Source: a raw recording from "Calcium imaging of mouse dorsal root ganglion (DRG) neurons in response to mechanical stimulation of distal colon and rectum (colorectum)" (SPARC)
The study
The authors image mouse dorsal root ganglia (DRG) still connected to the colorectum ex vivo, to characterise how colorectal sensory neurons respond to mechanical and chemical stimuli and where in the ganglia they lie.

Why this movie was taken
It is one of many recordings made across mice, spinal levels and stimuli, not selected for what it shows. It films the L2 DRG of mouse 20200624 (female, 18.2 weeks, saline group). The file name indicates mucosal shear (fluid flow along the colorectal lining; 20-30 ml/min in the record). VGLUT2 sensory neurons express GCaMP6f, brighter when calcium rises; only a small share of a ganglion's neurons serve the colon. Top: widefield fluorescence, reduced in size. Bottom: same field, aligned, each spot's rise over baseline relative to its surroundings (black none, white 4%), lightly smoothed in space and time. It hides field-wide changes; focus shifts, movement or debris can light it up, and rings or crescents during shifts are probably dust. 175 frames, one in 12 of 2100, cover about 35 s (timed from this mouse's other recordings), so brief events can be missed. Stimulus onset and scale are not recorded.

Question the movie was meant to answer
Do any neurons in this ganglion change their calcium signal during mucosal shear, and if so, where and when?

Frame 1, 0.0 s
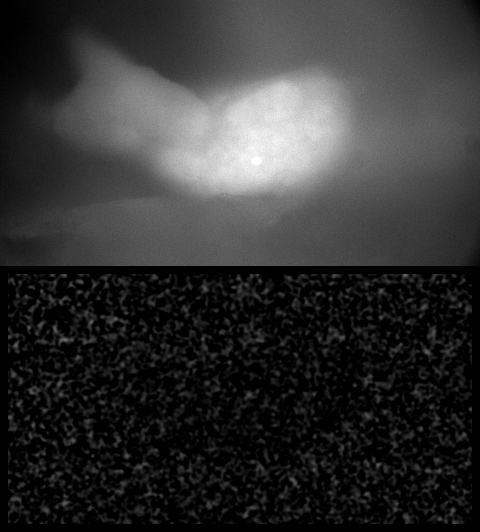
This L2 dorsal root ganglion holds the cell bodies of sensory neurons, each with one axon branch running to a peripheral target and another to the spinal cord. A small share of them may supply the colorectum. When flow shears the mucosa, sensitive endings there should depolarise, either directly through mechanically gated channels or through signals from the epithelium, and send spikes up the axon. Spikes that invade the soma open voltage-gated calcium channels, so GCaMP6f in these VGLUT2 neurons should brighten within a fraction of a second and fade over about a second or more as calcium is cleared. The test is whether any soma does so during shear.

At this moment no soma shows a local calcium rise: over the main lobe the change map holds only fine noise, no stronger than over the background. A slight excess inside the upper part of the dimmer, tapering tissue has no cell outline. That tissue is probably nerve or root, richer in axons, while densely packed somata give the main lobe its strong resting glow. One compact spot near the lobe's lower edge far outshines its neighbours yet is silent in the change map. It may be a neuron with high reporter expression or chronically raised calcium, perhaps from injury, so its brightness alone is not a response.

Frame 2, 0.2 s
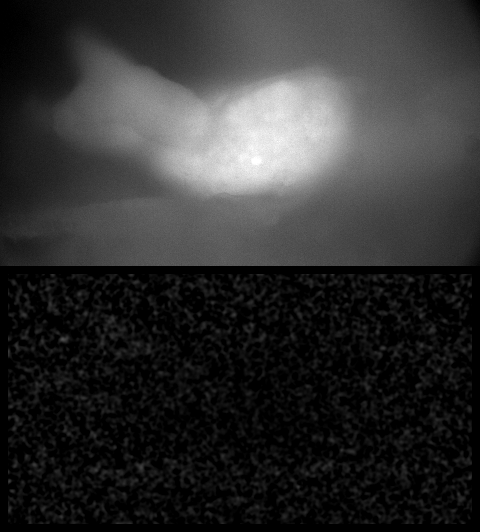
The ganglion's neurons stay quiet over these 0.2 s: no soma-sized calcium rise appears in the main lobe, and the very bright spot near its lower edge remains silent in the change map. A brief burst of spikes should already have begun to lift GCaMP6f in a responding soma, so probably either shear has not yet reached the colorectal endings or none of the neurons in view is firing enough to register. Single spikes could still go undetected, because they often add little calcium in a large soma and widefield light from neighbouring cells dilutes it.

A faint, diffuse excess already lies inside the upper part of the tapering tissue. Being there from the first moments, it is more likely an offset from baseline than a response beginning now. A single speck at that tissue's outer margin barely exceeds the noise, so I would not call it a neuron. The overall fall in noise probably reflects the smoothing in time, not calmer cells.

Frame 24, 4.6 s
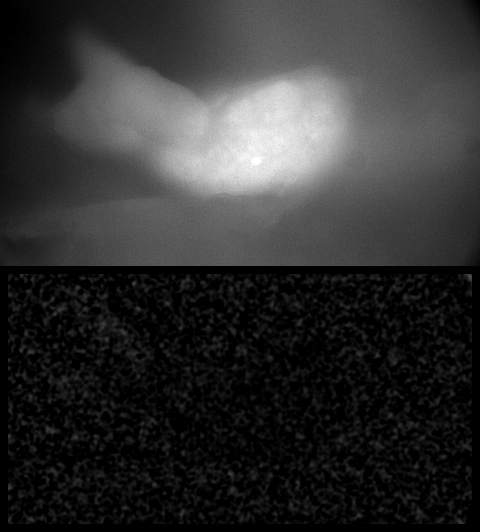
The ganglion's neurons remain quiet through these 4.4 s. No soma in the main lobe rises above the noise, and the very bright spot near its lower edge holds its glow without registering in the change map, as a steady, strongly labelled or calcium-loaded cell would. A colonic neuron firing a sustained train would keep its calcium raised for seconds and should be visible by now. Probably shear has not started, or the few colonic neurons in view are insensitive to it or fire too sparsely; these frames cannot separate those options.

What does change is a faint patch just beyond the outer tip of the tapering tissue, which brightens by about half a percent and fades roughly once a second, peaking near 0.4, 1.6, 2.6 and 3.6 s. Such clocklike pulsing outside the soma-rich lobe suggests that bath flow or some other mechanical rhythm is rocking the tip. The diffuse haze inside that tissue's upper part stays steady, with no rise and decay, so it is an offset rather than axonal calcium.

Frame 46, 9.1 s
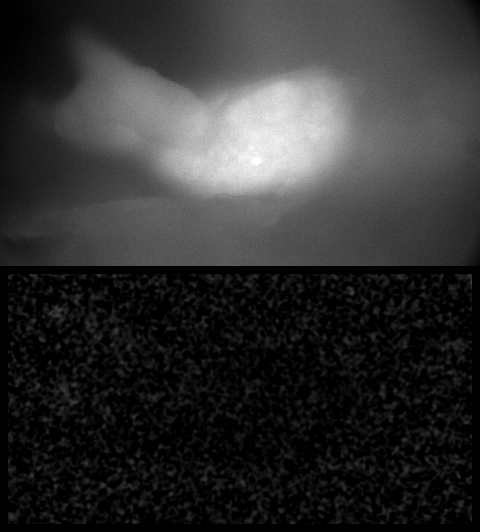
The ganglion's neurons stay quiet for another 4.5 s. No soma in the main lobe shows a calcium rise that holds or decays like a response, and the very bright cell-like spot stays silent in the change map. Spontaneous bursting is not apparent either, so a later response would stand out against a calm baseline.

If shear is already under way, this silence would not be surprising at L2. In mouse tracing, distal colon neurons concentrate at L6, with far fewer at T13-L1 and S1 (PMC11263295). Mucosal afferents are also only about 4% of mechanosensitive colonic afferents in the splanchnic nerves, against about 25% in the pelvic nerve (PMC6288476). Shear may also simply not have begun.

The haze inside the upper part of the tapering tissue persists unchanged. The patch beyond its tip keeps pulsing at one place, with peaks near 6.8, 7.8 and 8.9 s and a weaker one near 5.8 s. A fixed place and near-regular beat still suggest a gently rocking tip rather than axonal calcium.

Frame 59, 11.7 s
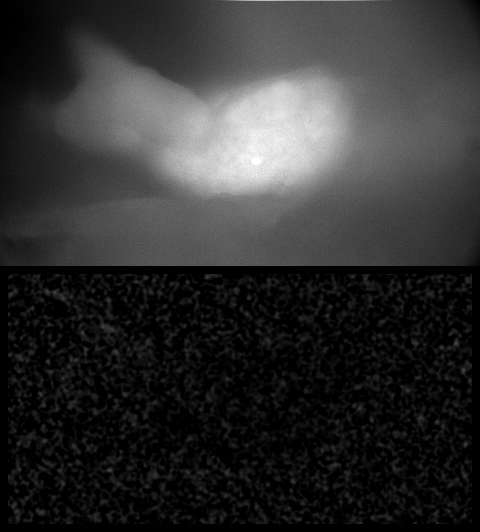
The ganglion's neurons remain quiet through these 2.6 s. No soma in the main lobe shows a calcium rise that builds or outlasts the noise, and the very bright cell-like spot keeps its steady glow. With nearly 12 s of calm, neither ongoing bursting nor a sustained reply to shear is apparent. Shear-sensitive colonic neurons may be absent from this view, lie too deep to register, or not yet have been stimulated.

The patch beyond the tapering tissue's tip peaks again near 10.1 and 11.1 s and is nearly gone between, about one cycle per second as before. Each cycle drops almost to nothing within about half a second and the patch has no cell outline, whereas calcium in a firing soma would usually decay more slowly and sum from burst to burst. Small back-and-forth movement of this lightly held end, perhaps from bath flow, is the likelier cause.

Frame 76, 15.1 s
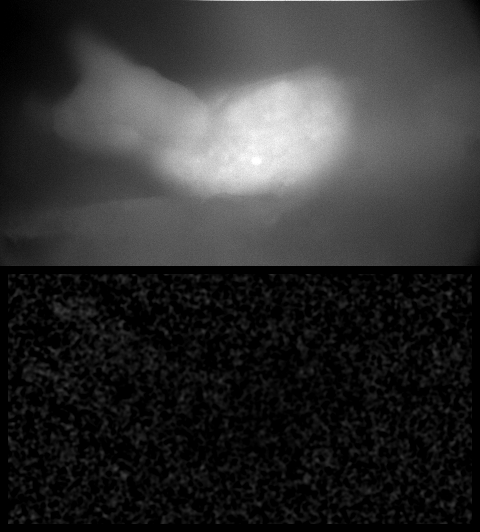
The ganglion's neurons remain quiet through these 3.4 s. No soma in the main lobe develops a calcium rise, and the very bright cell-like spot still holds its glow without a response. The map's noise is lowest over this bright lobe, so a sustained rise of even a percent or so in a superficial soma should show. That makes strong, lasting firing near the surface unlikely, but deep cells blurred by their neighbours' light, or neurons firing only isolated spikes, could still be missed.

The patch beyond the tapering tissue's tip pulses again near 12.1, 13.1, 14.1 and 15.1 s, and the end of this stretch catches it at a peak. The haze inside the tissue's upper part and near its outer edge is otherwise no stronger than before. The pulsing is not accompanied by any soma outline or by a change in the lobe, which fits a small rhythmic movement better than activity in a particular axon bundle, although a weak axonal signal cannot be excluded.

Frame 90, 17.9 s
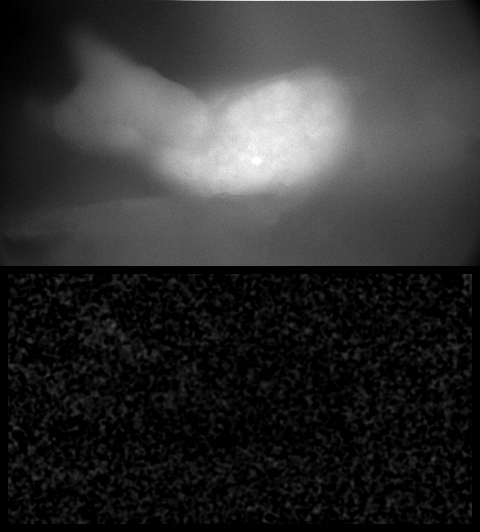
The ganglion's neurons stay quiet for another 2.8 s: no soma in the main lobe builds a calcium rise, and the very bright cell-like spot keeps its glow without responding. The recording is now about half over. If shear has already begun, its onset evoked no lasting burst in any neuron resolved here. That matters because rapidly adapting mechanosensitive afferents fire mainly at onset, and a few spikes could pass below detection, whereas slowly adapting ones should hold their calcium up while flow continues.

The patch beyond the tapering tissue's tip peaks near 16.5 and 17.5 s and is between pulses at the end. The haze inside the tissue's upper part holds its level and never gathers into a cell outline. A steady haze beside a regularly pulsing tip still fits slight movement against a fixed offset, probably not axons firing, though weak axonal calcium remains possible.

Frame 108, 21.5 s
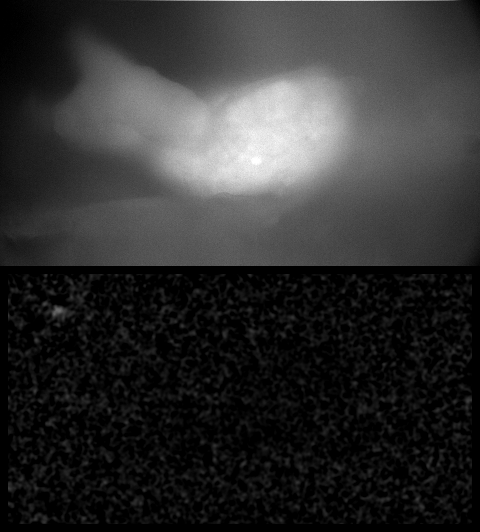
The ganglion's neurons remain quiet for another 3.6 s: no soma in the main lobe builds a calcium rise, and the very bright cell-like spot still does not respond. If flow is on, it is driving no sustained firing in the neurons resolved here.

The patch just outside the outer tip of the tapering nerve or root peaks near 18.5, 19.5, 20.5 and 21.5 s, the last being its strongest so far. It is about the size of a cell, but it returns at the same place about every second and falls almost to nothing between, as something moved by a regular mechanical rhythm would. It also lies in dim surroundings, where a little displaced light becomes a large percentage change. The same rhythm runs weakly along the tissue's upper border, as expected if the whole loose end rocks, probably with bath flow, and this weakens the case for axonal calcium. In the last 0.4 s the haze inside the tissue fades while the whole field dims very slightly, so that fading need not involve the axons.

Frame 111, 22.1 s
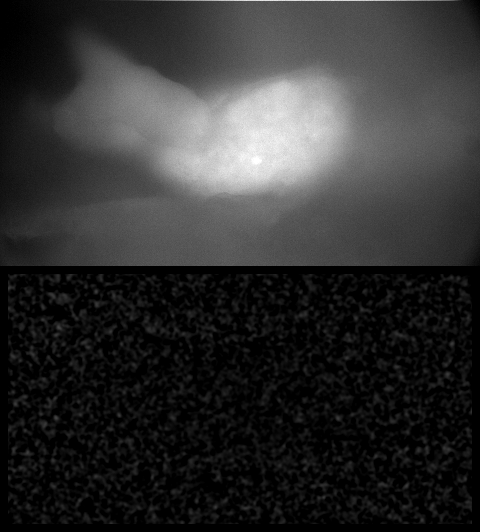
The ganglion's neurons remain quiet over this 0.6 s. No soma in the main lobe starts a calcium rise, and the very bright cell-like spot does not brighten, so there is still no sign of shear-driven firing.

The patch just outside the outer tip drops within 0.2 s and is lost in the noise by 0.4 s, the falling half of another roughly one-second cycle. A DRG soma that had fired enough to stand out in widefield would probably dim more slowly, because its large volume takes longer to clear calcium, so the quick loss still favours movement of the tip. Meanwhile the whole field, cell-free surroundings included, flickers slightly dimmer, by around half a percent in the lobe. Quieter neurons could not darken the background at the same moment, so a change in light or focus is likelier. The haze inside the tapering tissue has gone, and a trace just outside its upper border appears at the end.

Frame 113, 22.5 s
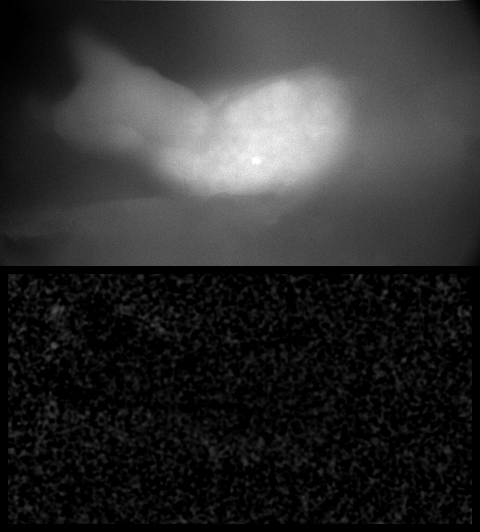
The ganglion dims as a whole over this 0.4 s, mostly in one step between 22.1 and 22.3 s. The fall is in the wrong direction for a response to shear, and the lobe, the tapering nerve or root and the cell-free surroundings take it together, so it is not neuronal calcium. A change in illumination or focus, or something disturbing the preparation, could cause it; whether flow started or stopped then is not recorded. No soma within the lobe rises against it, and the very bright cell-like spot shows no local response.

The tapering tissue loses proportionally more light than the lobe, so in the change map its interior turns dark while faint signal appears just outside its upper border and outer end. This abrupt reversal, in step with the field, shows how an optical shift can light up that border without any axon firing. The patch beyond the tip returns at 22.5 s, a second after its last peak and about three quarters as strong, so the rhythm continues across the step.

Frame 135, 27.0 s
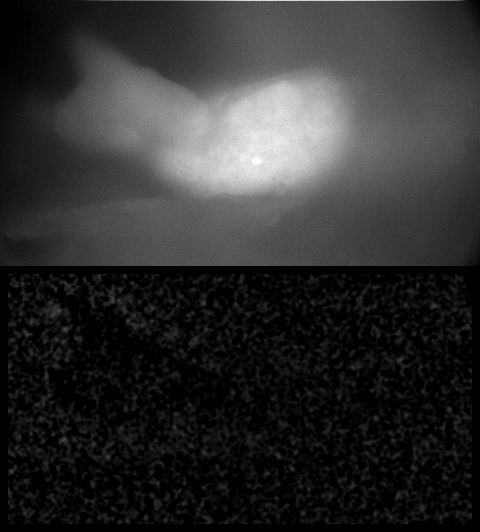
The ganglion's neurons remain quiet through these 4.5 s. No soma in the main lobe builds a calcium rise that stands clear of the noise, and the very bright cell-like spot still shows no response. The field-wide dimming finishes by about 23 s and then holds, leaving the lobe roughly 2-3% and the tapering tissue about 5% below their earlier displayed brightness. If that step marked the start of flow, which is only a guess, no resolved neuron answered it with lasting firing.

The change map now outlines the tissue: haze persists just outside the upper border and outer end of the tapering nerve or root, a weak band lies along the lower margin of the tissue and lobe, and the tapering interior stays dark. All of this came in with the dimming and persists, so it probably reflects uneven loss of light or a small focus change. Bleaching is too gradual to produce it. The patch beyond the tip continues at about one pulse per second, peaking near 23.7, 24.7, 25.7 and 26.8 s, and the ganglion shifts very slightly between about 26.1 and 26.7 s.

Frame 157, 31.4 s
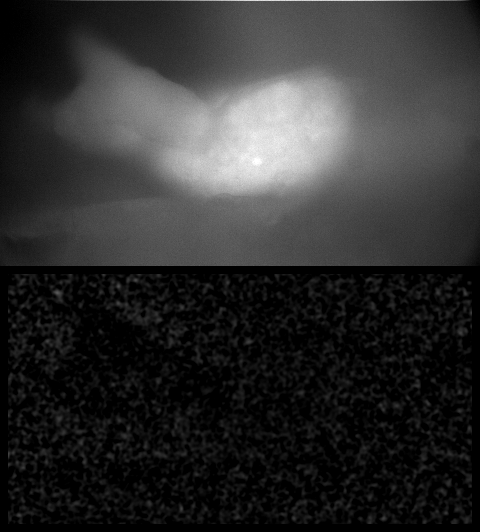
The ganglion's neurons stay quiet for another 4.4 s: no soma in the main lobe builds a calcium rise, and the very bright cell-like spot still does not respond. With about 90% of the recording seen, any slowly adapting shear-sensitive neuron near the surface has either not been driven or is not in view. A rapidly adapting neuron's few onset spikes could have stayed below detection, although a strong burst should outlast the 0.2 s between frames, because somatic calcium takes longer than that to clear.

The patch just outside the outer tip of the tapering nerve or root pulses near 28.0, 29.0, 30.0 and 31.0 s, strongest at first and weak by the last. Repeated brightening at one spot could suggest a cell firing in bursts, but this spot lies beyond the tissue's edge, keeps an almost fixed period and shows no summation. The rim along the upper border persists while the tissue's interior stays dark. Small regular movements of the tip, driven by bath flow or a pump, remain likelier. Colonic contractions tugging on the nerve are less likely if the bath held nifedipine, as in a comparable preparation (PMC6513768).

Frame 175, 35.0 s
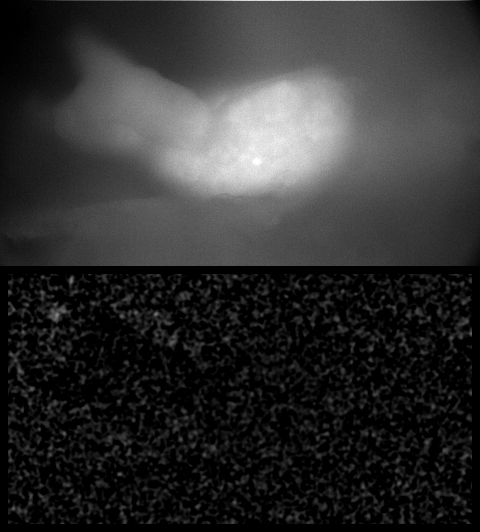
The ganglion's neurons end the recording as quiet as they began: over these last 3.6 s no soma in the main lobe builds a calcium rise, and the very bright cell-like spot still does not respond. Across about 35 s, then, no resolved neuron shows a convincing response to shear. Few or no colonic afferents in view, or few tuned to light mucosal shear at this spinal level, would explain that, but so would flow that never started within the recording. Deep cells, isolated spikes, or a neuron firing steadily throughout could also have escaped, and so could very brief activity that left little calcium behind.

The patch beyond the outer tip of the tapering tissue pulses near 32.0 and 33.2 s, weakly near 34 s, and is strong again at the end, with haze just outside the upper border. Part of that final gain is probably noise, because the whole map turns grainier as the time smoothing runs out. A roughly one-second beat has now lasted the whole recording, through the field-wide dimming, so a mechanical rhythm explains it better than axonal calcium.

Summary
This L2 ganglion holds sensory somata, a few of which may supply the colorectum. Shear should depolarise sensitive endings in the mucosa, and spikes reaching the soma should admit calcium and brighten GCaMP6f. From 0 to 35.0 s, no soma in the main lobe showed a calcium rise that built and decayed, and a very bright, cell-like spot near the lobe's lower edge never responded. Two other things changed. A faint patch just beyond the outer tip of the tapering nerve or root pulsed about every 1.05 s from start to end, typically by half a percent. The whole field dimmed from about 21.3 s, mostly in one step between 22.1 and 22.3 s, and stayed dim, with the lobe losing roughly 2-3% and the tapering tissue about 5% of displayed brightness. Steady haze, present from the first frames inside the tapering tissue's upper part, then flipped to just outside its border. Cell-free surroundings dimmed too, so light or focus, not calcium, probably changed. The neurons therefore appeared quiet throughout, with neither spontaneous bursting nor sustained firing detected.

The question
No neuron showed a convincing calcium change during this recording, so there is no response to place or time. The quiet lobe at 0.0, 9.1, 17.9, 22.5 and 35.0 s shows this, and the patch at 21.5, 28.0 and 35.0 s lies outside the tissue. The movie answers the question only partly. It argues against lasting rises of a percent or more in superficial neurons. It cannot show that L2 lacks shear-sensitive neurons, because shear onset is unknown and may fall outside these 35 s. Deep cells, isolated spikes, very brief activity and firing that was steady throughout could all be missed. Silence is plausible at L2: in mouse tracing, proximal colon neurons lay at T8-L1 and distal ones mainly at L6, with fewer at T13-L1 and S1 (PMC11263295), and mucosal afferents are rare in splanchnic nerves (PMC6288476).

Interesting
1. The patch beats at one place with a nearly fixed period. The same beat appears there in two other recordings of this ganglion, one of them probably under distension, so it is not tied to shear. A perfusion pump or bath flow rocking the tip is likely; a faster vibration could look this slow at five frames a second. Colonic contractions are less likely if nifedipine was in the bath, as in a comparable preparation (PMC6513768). I am confident it is rhythmic and fairly confident it is not neuronal. Pausing the pump while filming at full frame rate would test this.

2. The field dims abruptly near 22.2 s. It could be a lamp change, a focus shift or a disturbance when flow was switched; I am confident it is not a neuronal response but unsure of its cause. A logged stimulus trigger and a calcium-independent reference signal would separate these.

3. One cell-like spot far outshines its neighbours without responding. It may be a neuron with unusually high reporter expression, or an injured one with chronically raised calcium; autofluorescent debris is also possible. High potassium should brighten a healthy neuron, a dead-cell dye would test for membrane damage, and high potassium would also show whether the quiet ganglion is viable.

